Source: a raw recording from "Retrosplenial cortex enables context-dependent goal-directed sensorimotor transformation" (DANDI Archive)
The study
Thirsty head-fixed mice learn to lick for water within 1 s of a 3 ms deflection of one whisker, but only while one of two background noises plays (alternating every 20 trials); licking after a 10 ms tone is always rewarded. The authors ask how context changes the flow of cortical activity from sensation to movement.

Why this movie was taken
One of many sessions, not chosen for what it shows. Awake mouse PB185, left dorsal cortex, widefield fluorescence through the cleared skull; single cells are not resolved. jRGECO1a (mouse line inferred): brighter means more neuronal population calcium, but blood volume also alters brightness. One dF/F panel, black -1.6% to white +6.3%, each pixel's 25th percentile subtracted; no haemodynamic, motion or bleaching correction. Anterior right, lateral up, midline at bottom; top right corner is outside the brain and can flicker. 0-29.85 s, 0.15 s a frame (15 raw frames averaged). Brown noise (whisker rewarded). Whisker 2.9 and 12.7 s (first licks ~3.5, ~13.2); tone 21.0 and 28.4 s (licks ~21.4, ~28.9); all watered. Other movements unlisted. Approximate atlas positions (x, y %): whisker S1 (36,42), S2 (34,26), auditory (26,18), tongue/jaw S1 (61,41), tongue/jaw M1 (74,52), anterolateral motor (80,66), whisker M1/M2 (70,81), retrosplenial (43,90).

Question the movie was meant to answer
Does cortical brightness change around whisker deflections, tones and licks, where and when, and do the two stimuli differ?

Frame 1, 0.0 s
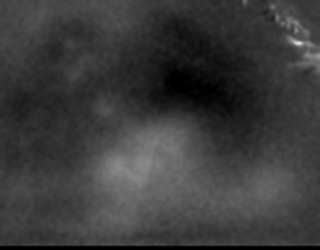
The dorsal cortex of this awake mouse is a linked sheet of sensory and motor areas. A whisker deflection normally reaches whisker S1 and S2 through brainstem and thalamus, while a tone reaches auditory cortex. Both can recruit frontal areas, including whisker motor and anterolateral motor cortex, which helps plan and drive licking; tongue and jaw S1 and M1 take part in the movement itself. jRGECO1a reports calcium entering active neurons, summed over dendrites, axons and cell bodies, so each pixel is a population signal, blurred by indicator decay (half-time roughly 0.1 to 0.4 s in other mice [PMC6181368]) and mixed with blood-volume changes. Brown noise marks the context in which a whisker touch earns water, so whisker and tone trials should end in the same lick after entering cortex by different doors.

Almost three seconds before the first deflection, the cortex is already unevenly active. Calcium signal is moderately raised medial to whisker S1, in what is probably limb/trunk somatosensory and parietal cortex, with a weaker patch in medial frontal cortex. Tongue/jaw S1 and its lateral surroundings are lowest, and whisker S1 itself is only faintly raised. This pattern could reflect spontaneous activity, posture or limb movement, or blood volume; one frame cannot separate them. Any evoked response must be judged against this changing background.

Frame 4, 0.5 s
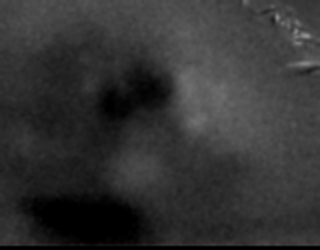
Activity is rearranging between areas with no stimulus or listed lick, so this is ongoing cortical activity, possibly tied to unlisted movement. Tongue/jaw S1, lowest at the start, loses its trough by 0.3 s, when a small patch brightens near its medial edge. By 0.5 s the rise extends anteriorly and laterally toward tongue/jaw M1. Orofacial movement could recruit these areas, as could spontaneous sensorimotor activity; the frames cannot tell which.

Meanwhile the limb/trunk and parietal signal fades, and whisker S1 and the cortex just anterior to it become low, with a sharp border against the raised face cortex. Retrosplenial cortex falls at 0.2 s, partly recovers, then falls again, so it is fluctuating rather than steadily declining. Changes this quick and this regional favour shifts in neuronal firing over blood volume, which usually varies over about a second or longer, though motion also remains uncorrected. Whisker S1 is therefore a moving baseline for the coming touch.

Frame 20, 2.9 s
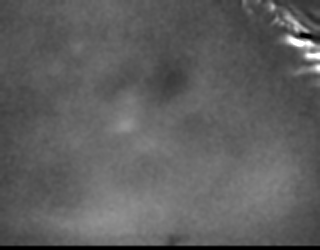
Before the touch, orofacial sensorimotor cortex swings repeatedly between high and low calcium without a listed lick. Tongue/jaw S1 peaks at 0.6 s, again at 1.7 s, falls by 2.1 s, then reaches its highest level, about 4.5%, at 2.6 s in a broad patch reaching toward tongue/jaw M1; at 1.2 s and 2.1 s a trough spans the border of whisker S1 and face cortex. At the last peak, limb S1 drops into a deep trough while face cortex is high, so neighbouring body maps are driven in opposite directions. Corticocortical and thalamic connections could share such swings in quiet wakefulness, but the area outside the brain flickers weakly from about 2.0 s, so small unlisted movements may drive the later ones. Their speed still favours firing, though a vessel-like line medial to them from 0.6 to about 2.1 s shows that blood volume or motion also contributes.

By 2.9 s these swings have subsided, and retrosplenial and medial frontal cortex are mildly raised. A small spot brightens at the medial edge of whisker S1. This frame coincides with the deflection, so the spot could be the first touch response or more ongoing activity; growth in the next frames would favour touch. Flicker outside the brain also strengthens here, so movement may be starting with the stimulus or just before it.

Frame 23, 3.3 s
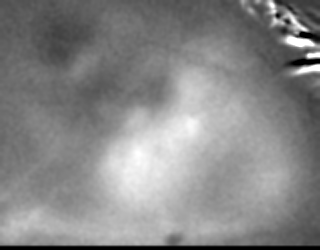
The touch probably enters cortex as a brief, local response, then gives way to a much larger sensorimotor wave before the first listed lick. At 3.0 s a small focus brightens within whisker S1, with a fainter one near S2, as expected for one deflected whisker and as whisker deflection does in other mice [PMC8285666]; the S1 focus fades by 3.1 s. The spot at 2.9 s lay more medially and anteriorly, so it did not simply grow into this response and may have been ongoing activity.

Anterolateral and neighbouring medial frontal cortex holds its mild rise at 3.0 s while its surroundings dim. Calcium then rises broadly, and by 3.3 s it is strongest in probable limb and trunk S1, near 6%, extending into tongue/jaw S1, while whisker S1 gains little and a trough deepens near auditory cortex. This probably reflects body and orofacial movement beginning before the tongue reaches the spout, mixed with lick preparation; strong flicker outside the brain throughout this rise supports early movement. The rapid rise favours firing over blood volume, although uncorrected motion could contribute.

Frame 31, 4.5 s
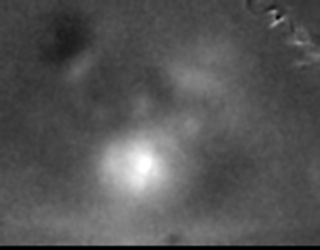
Licking begins during a broad sensorimotor state, which then breaks down and leaves hindlimb/trunk S1 selectively active. Around the first listed lick, calcium peaks in probable hindlimb and forelimb S1, while face cortex and the frontal areas stay raised. A small focus at the anteromedial edge of whisker S1 at 3.5 s could reflect whisker or face movement. Tongue/jaw S1 keeps a separate patch through about 4.2 s, consistent with tongue contact and drinking, then fades as frontal activity collapses.

Hindlimb/trunk S1 stays at its ceiling until 3.8 s, drops by 4.1 s, then rebounds to nearly 6% by 4.3 s and persists at 4.5 s. The area outside the brain changes sharply as the rebound comes, so this second pulse probably reflects renewed posture or limb movement rather than a lasting touch response. The midline climbs from about 3.2 s with the surge and peaks at 3.9 to 4.1 s, later than the cortex, with a joining vessel brightening alongside. A calcium-insensitive control mouse also shows its midline and branching vessels brighten, so blood volume or brain motion contaminates this phase. The posterior, probably visual, trough at 3.8 s and the later auditory trough are more regional than anything in that control, which favours reduced firing.

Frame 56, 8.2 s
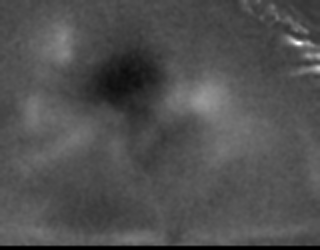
The hindlimb/trunk S1 burst winds down in pulses over more than a second, with smaller peaks at 5.0 and 5.3 s and little left by 6.0 s. The area outside the brain keeps flickering until 5.7 s, as expected if the movement or posture change behind the burst is ending. Auditory cortex flips from its trough to a bright patch at 4.8 s without a tone, perhaps from self-made sound or rebound, and retrosplenial cortex is low by 5.7 s.

At 6.0 s cortex around auditory, S2 and whisker S1 brightens, and a sharp flicker outside the brain at 6.2 s suggests an unlisted movement. By 7.0 s a focus stands out at the anterior edge of whisker S1. Blood probably contributes strongly to the broad rise that follows: a branching vessel, probably a vein draining to the midline sinus, brightens from 6.0 to 7.8 s along with much of the cortex. Fresher, more oxygenated blood, or the early fall in haemoglobin seen in draining veins when other mice locomote [PMC11931294], would absorb less light.

Firing still changes beneath it. Probable visual cortex falls by more than 4% within half a second into a deep trough at 7.4 s, too regional for the vessel signal to explain. By 8.2 s lateral whisker S1 lies in another deep trough while tongue/jaw cortex is raised. That opposition favours reduced whisker S1 firing.

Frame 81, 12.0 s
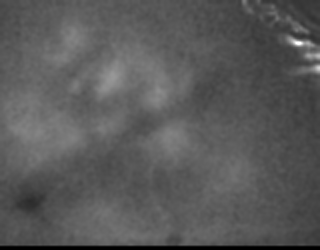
Without a stimulus or listed lick, cortical areas take turns losing and regaining activity, probably as ongoing activity of quiet wakefulness. The area outside the brain is nearly still throughout, which argues against large body movement, although whisking or small face movements could escape it. Whisker S1 leaves its trough by 8.9 s while face S1 brightens; at 9.4 s a deep trough occupies limb S1, and by 10.2 s that cortex has recovered while probable visual cortex, raised until just before, has fallen low, deepest near 10.1 s. Each deep trough is regional and gone within about a second, as expected if a local network briefly loses its shared excitatory drive; active and silent states also alternate during quiet wakefulness in other mice [PMC5444901]. These frames cannot show whether one trough travels.

Whisker S1 is raised at 10.2 s where it was low at 8.2 s. Its border with face S1 then develops a focus that broadens by 11.4 s, perhaps from whisking or snout movement. A vessel leading to the midline also brightens then, so blood volume may inflate the rise.

By 12.0 s activity has split into patches in whisker, face and limb S1, leaving an uneven, raised baseline for the next touch.

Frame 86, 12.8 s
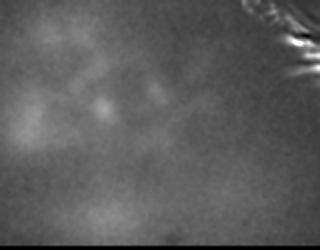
The second touch probably reaches cortex now, as a small population in whisker S1 fires together. At 12.6 s whisker S1 is nearly flat; by 12.8 s, just after the deflection, a compact focus stands out there, with a fainter band near S2. The focus lies on the same spot as the one after the first touch and stands out as strongly, as expected if thalamic input from the same whisker reaches the same cortical column, with S2 recruited through S1 or its own thalamic input. Foci also arise spontaneously nearby, but a repeat at one fixed site right after each deflection makes a touch response the better reading.

The second focus, at the border with face S1, is already bright at 12.4 s and still visible at 12.6 s, so the touch did not start it. Probable visual cortex also brightens before the touch. Retrosplenial cortex and much of the medial sheet rise with the S1 focus, perhaps through arousal, movement or blood volume. Beforehand, limb S1 peaks at 12.2 s and much of cortex dips by 12.3 s, so this touch arrives during rapid ongoing fluctuations. Anterolateral motor cortex shows no distinct focus yet.

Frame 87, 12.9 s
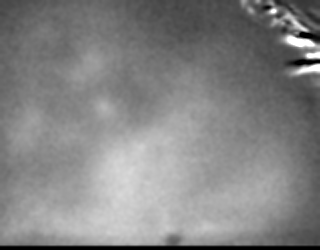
The cortex passes within one frame from a local touch response to a broad sensorimotor state, about 0.3 s before the first listed lick. The whisker S1 focus is already fading at 12.9 s while the band near S2 persists. The first touch also gave a focus lasting about one frame, followed by a large medial rise; this repeat strengthens the link to touch, though two trials remain few. The focus at the face S1 border has vanished, fitting a separate origin.

Calcium now rises most in probable limb/trunk S1, and also in retrosplenial and frontal cortex, where a broad patch spans anterolateral and medial motor areas. Frontal recruitment fits lick preparation, while the limb/trunk signal more likely reflects posture or limb movement. The area outside the brain, still for the previous six seconds, begins to flicker at 12.8 s and jumps in this frame, so the mouse is probably already moving before its tongue reaches the spout. Cortex just anterior to the whisker S1 focus stays comparatively low, so the rise is regional as well as widespread. Its speed favours firing over blood volume, but motion could add to it.

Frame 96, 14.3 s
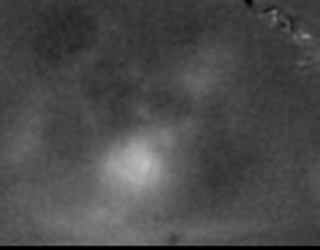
The second touch ends in the same sequence as the first, so the large response appears tied to the lick and its accompanying body movement. Hindlimb/trunk S1 is already at its ceiling by 13.1 s, just before the first listed lick, and the surge then extends as a band into forelimb S1, as expected if the mouse braces or moves its limbs before its tongue arrives. Tongue/jaw S1 follows, with a separate patch clearest at 13.5 s that fits tongue contact and drinking, while a broad arc of frontal motor cortex stays raised. Whisker S1 and S2 fall low relative to it at 13.3 s, and the deepest trough lies further posterior by 13.5 to 13.7 s, perhaps through inhibition or lost drive.

By 14.1 s the frontal and face signals have largely collapsed. Hindlimb/trunk S1 dips at 13.8 s, partly rebounds at 14.1 s as the area outside the brain flickers again, and outlasts them, repeating the first trial's order and making chance posture changes less likely. The midline and joining vessel rise from 12.9 s and peak at 13.5 to 13.7 s, so lick-linked brain motion or blood-volume change probably adds to the peak.

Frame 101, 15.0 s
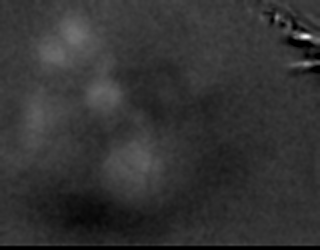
Hindlimb/trunk S1 winds down in pulses, then posterior sensory areas become active without a listed stimulus. Its calcium signal dips at 14.4 s, rebounds at 14.6 s and is mostly gone by 14.8 s, as expected if a few posture or limb adjustments end the post-lick movement. Tongue/jaw S1 loses its remaining patch by about 14.7 s, perhaps as drinking-related input ends.

Whisker S1 then regains a small focus, faint at 14.8 s and clear at 15.0 s, when two more foci appear abruptly in or near auditory cortex; probable visual cortex also brightens. With no tone or deflection, these are probably spontaneous activity, though whisking or self-made sounds could drive them. Whisker S1 and auditory foci therefore do not by themselves identify a stimulus, a caution for the coming tone.

Retrosplenial cortex falls abruptly into a trough at 15.0 s while its lateral neighbours rise. That regional opposition suggests reduced firing, though motion or blood volume near the midline could contribute.

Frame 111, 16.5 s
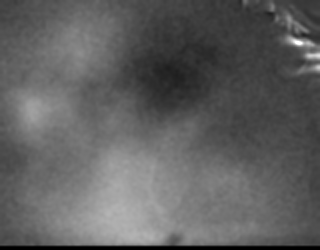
Without a stimulus or listed lick, the cortex passes from local sensory activity into a broad medial rise. Probable visual cortex brightens from 15.3 s, peaks around 16.1 to 16.2 s and shrinks to a focus by 16.5 s. At 16.1 s a small population near the whisker S1–face border lights up as strongly as the touch-evoked foci, dims within a frame as a dark crescent forms beside it, and a broader patch lights up again at 16.4 s. By 16.5 s a deep trough covers neighbouring face cortex, perhaps from local inhibition or lost drive after these bursts.

Retrosplenial cortex, deeply low at 15.5 s, recovers and becomes strongly raised with limb/trunk S1 by 16.5 s, in a jump of nearly 3% within one frame. The area outside the brain flickers as abruptly as it did around the licks, so the mouse probably starts an unlisted movement, with arousal possibly rising too; a large medial rise does not by itself mark a rewarded trial. Auditory cortex also rises by about 2% in this frame without a listed tone, perhaps from self-made sound, so the medial surge is not its only partner.

The medial vessel again brightens 2 to 3 s after the first lick, fitting a delayed blood response. A dark spot at the midline returns with the rise, as it did in the earlier surges, and warns of motion or vascular change.

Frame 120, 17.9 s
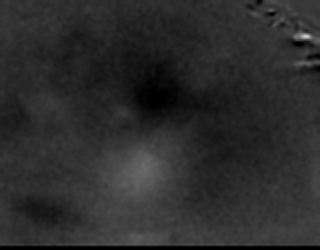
The cortex runs through nearly the whole post-lick sequence with no stimulus or listed lick, so that pattern probably reflects body movement or arousal more than reward or touch. By 16.7 to 16.8 s calcium surges to nearly 5% in hindlimb/trunk S1, continuous with forelimb S1 and a broad frontal motor arc, while whisker S1 and adjoining face cortex stay low and auditory cortex peaks and then fades. Continued flicker outside the brain supports an unlisted movement. The frontal signal is largely gone by 17.4 s; hindlimb/trunk S1 then rebounds at 17.5 s, just as the area outside the brain shifts again, and is still weakly raised at 17.9 s. The rebound seen after licking therefore does not need a listed lick or reward. An unlisted lick is possible, though no distinct tongue/jaw patch appears. This weakens my earlier link between the large response and the lick itself.

Probable visual cortex flips from a bright focus to a deep trough by 17.1 s and recovers by 17.7 s, perhaps from inhibition or lost drive. The midline and vessels are bright from 16.7 to 17.1 s, so motion or blood volume contaminates the peak. By 17.9 s new troughs occupy the whisker–face S1 border and posteromedial cortex.

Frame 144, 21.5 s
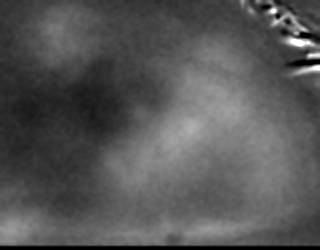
The tone enters cortex through auditory populations, and the mouse reaches its lick in the same broad sensorimotor state as on the touch trials. Auditory cortex has faded to about zero by 21.0 s, then rises by some 3% to a bright patch at 21.2 s, the first frame after the tone. The patch holds at 21.3 s and halves by 21.5 s while whisker S1 shows no touch-like focus, so the two stimuli open different sensory doors. Auditory cortex rose almost as much in an unlisted episode earlier, and the area outside the brain starts to flicker with this patch, so self-made sound could contribute, but the timing strongly favours the tone. At 21.5 s, just after the first lick, calcium is high from hindlimb and forelimb S1 into tongue/jaw cortex, with an arc through frontal motor areas, while whisker S1 and S2 are low. The brightening midline again suggests motion or blood-volume contamination.

Beforehand the mouse is probably still, as nothing flickers outside the brain, yet the cortex is busy. Hindlimb S1 and posteromedial cortex drop into a deep shared trough at 18.5 s that eases and returns at 18.8 s; a trough then occupies whisker S1 at 19.1 s and is gone by 19.4 s. Probable visual cortex and patches of whisker S1 become active, followed by medial motor cortex by 20.3 s, so frontal activity can rise without a stimulus; it has faded by 21.0 s.

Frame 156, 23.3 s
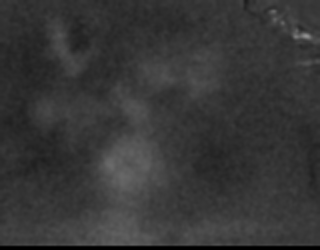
Licking on the tone trial ends in the same order as on the touch trials, so the late sequence belongs to movement and drinking rather than to the stimulus. At 21.8 s calcium surges in hindlimb and forelimb S1, with a separate band in tongue/jaw S1 that fits tongue contact; hindlimb S1 reaches about 4.6%, less than the 6% or more of both touch trials. Hindlimb/trunk S1 dips at 22.1 to 22.2 s and rebounds by 22.4 to 22.5 s, when the area outside the brain shifts again. It outlasts the frontal and face signals, which have collapsed by 22.8 s, and is weak by 23.3 s, as expected if postural or limb adjustments wind down.

Probable visual cortex drops into a deep, rounded trough at the peak, partly recovers by 22.1 s, and drops again at 22.2 s. Similar troughs came with earlier surges, so inhibition or lost drive during movement is plausible, though the bright midline from 21.8 to 22.4 s warns of motion or blood-volume change. Auditory cortex, already fading when the surge peaked, is near baseline by 22.1 s, as expected after a brief tone response. Small foci near S2 and the whisker–face border at 22.6 s, and a strip in auditory cortex at 23.3 s, suggest local ongoing activity resuming.

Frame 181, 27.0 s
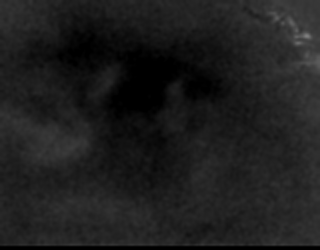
Sensory cortex becomes active with no listed stimulus or lick, in bursts separated by deep troughs, then most of the sheet dims together shortly before the next tone. Calcium in probable visual cortex rises from 23.9 s and is high to about 24.6 s, drops away at 24.8 s, then returns by 25.2 s and spreads medially by 25.8 s. A deep trough fills whisker S1 and its surroundings at 24.2 s; by 24.5 s that cortex is active again, as if a quieted network rebounds. The whisker S1 focus then shifts to the face S1 border by 25.2 s and to posterior whisker S1 by 25.8 s. Auditory cortex shows a bright patch at 24.9 s without a tone, almost as distinct locally as after the first tone though weaker overall. From 24.3 s the area outside the brain is still, which favours spontaneous firing over large movements, though whisking could escape notice.

Other areas lose activity in turn: posteromedial cortex with retrosplenial from 23.7 to 23.9 s, then an arc from face S1 into frontal motor cortex at 25.8 s. Tongue/jaw S1 partly recovers by 26.4 s, leaving a trough around anterior whisker S1. By 27.0 s that trough has widened toward auditory cortex and the visual signal has largely collapsed. Loss of shared drive is plausible, though the sheet-wide dimming could include blood volume.

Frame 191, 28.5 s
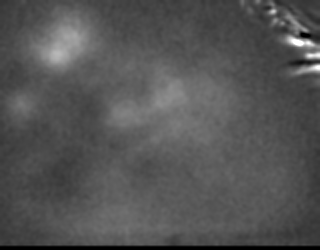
The tone probably reaches cortex now, as auditory populations fire together about 0.4 s before the first listed lick. Two adjoining foci in or near auditory cortex brighten strongly by 28.5 s, perhaps separate auditory fields tuned to this tone. The stronger one lies where the first tone's response was strongest, and auditory cortex reaches the same level, about 3%, so both tones drive the same populations. Weaker foci were visible at 28.1 and 28.2 s, and a patch came and went at 27.4 s, so this tone adds to ongoing activity where the first arrived on a quiet baseline. The response lies well lateral to the touch foci in whisker S1.

Beforehand, anterior whisker S1 flips from deep trough to bright focus within 0.3 s, as if a quieted network rebounds; activity then spreads toward S2 by 27.4 s and reaches the face border by 28.2 s. The whisker S1 foci at 28.5 s therefore need no tone. Retrosplenial and frontal cortex rise diffusely, perhaps through arousal, lick preparation or blood volume, without the full limb S1 surge yet. The area outside the brain, still until now, jumps in this frame, so movement begins alongside the auditory response.

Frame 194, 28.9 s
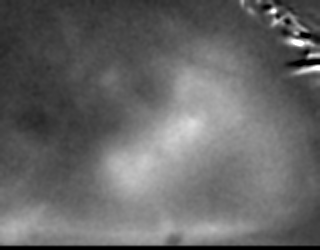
The cortex hands over from a brief auditory response to the sensorimotor state that precedes licking. Auditory populations are already dimming at 28.7 s and have lost their foci by 28.9 s, as expected after a 10 ms tone. The first tone's patch ran the same course, near its peak for two frames and halved by the third, so the two tones gave closely matching responses. The touch foci were similarly short-lived, so each stimulus probably enters through its own area and both trial types then converge.

Probable forelimb S1 brightens by 28.7 s, about 0.2 s before the first listed lick, together with face cortex and a patch near anterolateral motor cortex. Hindlimb/trunk S1 follows, becoming a distinct peak by 28.9 s. Forelimb and orofacial movement, then bracing, could produce this order, with lick preparation adding to the frontal signal; continued flicker outside the brain supports movement. Probable visual cortex swaps a small focus for a trough, and a small spot appears near S2. The brightening midline again warns of motion or blood-volume change.

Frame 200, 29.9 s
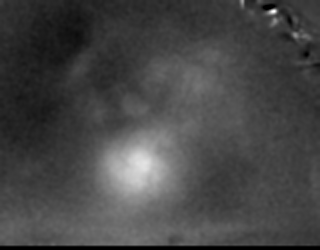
Licking on the second tone trial reaches the same late stage as the other three rewarded trials: hindlimb/trunk S1 stays active after the broad sensorimotor state breaks down. The limb band fades by 29.3 s while face cortex and the frontal arc stay raised. Hindlimb/trunk S1 then rebounds at 29.6 s and is strongest, about 5%, at 29.9 s, when frontal activity has collapsed and only a weak face signal remains. The area outside the brain flickers at 29.7 to 29.9 s, as it did with the rebound on the other trials, so renewed posture or limb movement probably drives this pulse. The midline has dimmed by then, so brain motion or blood volume explains it poorly.

Probable visual cortex falls into a deep trough at 29.4 to 29.6 s and only partly recovers by 29.9 s, perhaps through inhibition or lost drive. Auditory cortex is now low, with no lasting tone response, while small foci return to whisker S1.

Across these four trials, stimulus differences are brief and local, whereas the later response is shared. The similar unlisted episode near 17 s, with its own rebound, argues that body movement or arousal contributes much of it.

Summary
The dorsal cortex takes in touch and sound through separate sensory areas, and both can engage the motor networks that produce licking. jRGECO1a reports this as population calcium, mixed here with uncorrected blood-volume and motion signals. In this mouse the sheet was never quiet: areas brightened and fell into regional troughs within about a second (limb S1 at 9.4 s, visual cortex at 7.4 s, whisker S1 at 8.2 and 24.2 s), mostly while the area outside the brain was still.

Whisker deflections were each followed by a small, brief focus at the same spot in whisker S1, with weaker ones near S2 (3.0 and 12.8 s). Both tones were followed by auditory responses of about 3% at the same site, halved within about 0.3 s (21.2 and 28.5 s). On all four trials, activity then spread across limb and face S1 and frontal motor cortex around the first lick. Frontal activity collapsed while hindlimb/trunk S1 outlasted it (4.5, 14.3, 22.4 to 23.3, 29.9 s), probably because of posture or limb movement. A similar sequence ran without a listed event at 16.5 to 17.9 s, when flicker outside the brain points to an unlisted movement.

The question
Largely answered for this clip. Brightness changed around every rewarded trial, and early differences fit the stimuli: whisker S1 and near S2 after touch, auditory cortex after tone. The touch foci were the two strongest at their site in the whole clip, and the two tone responses the strongest at theirs. The large rise began before the first listed lick on both touch trials (3.3, 12.9 s) and both tone trials (21.3, 28.7 s), then followed a similar course on all four. Hindlimb/trunk S1 rose higher after touch (above 6%) than in the initial surge after tone (4 to 5%), but another session from this mouse showed no clear difference of that kind.

Limits remain. There are two trials per stimulus, and unlisted foci or patches occur in the same areas (auditory at 15.2, 16.7 and 24.9 s; whisker S1 at 26.0 s). Flicker outside the brain starts with or within about 0.2 s of the sensory response on every trial, so preparation, licking and other movement cannot be separated; in a delayed whisker task, widespread activity before licking also largely followed movement [PMC8285666]. The midline and vessels brighten in a calcium-insensitive control mouse too, so those signals are not calcium. With one noise context, context effects cannot be tested.

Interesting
1. Hindlimb/trunk S1 dips and rebounds after licking begins on all four trials and after the unlisted surge (17.5 s), outlasting frontal activity. Each rebound comes with a change outside the brain, so it could report bracing, stepping or resettling. I am confident of the pattern, moderately of a movement cause; filming the limbs and body with haemodynamic correction would test it.

2. Probable visual cortex drops into a trough 0.5 to 1 s into all five surges (3.8, 13.7, 17.1, 21.8, 29.4 to 29.6 s). Movement-linked inhibition or lost drive is possible, but similar troughs also come without a surge (7.4, 10.1 s), so the link may be partly chance. No such regional trough stood out in the sampled control frames, which favours firing over blood. Confidence is moderate; visual-area mapping and many trials would test it.

3. Whisker S1 and its face border alternate between deep trough and focal activity without a stimulus; anterior whisker S1 flips within 0.3 s shortly before the last tone, while nothing flickers outside the brain. Local loss of drive and rebound, or whisking, could explain this. Confidence in the mechanism is low; whisker video with electrode recordings of S1 firing would distinguish them, and many trials could show whether the prior state alters touch responses.

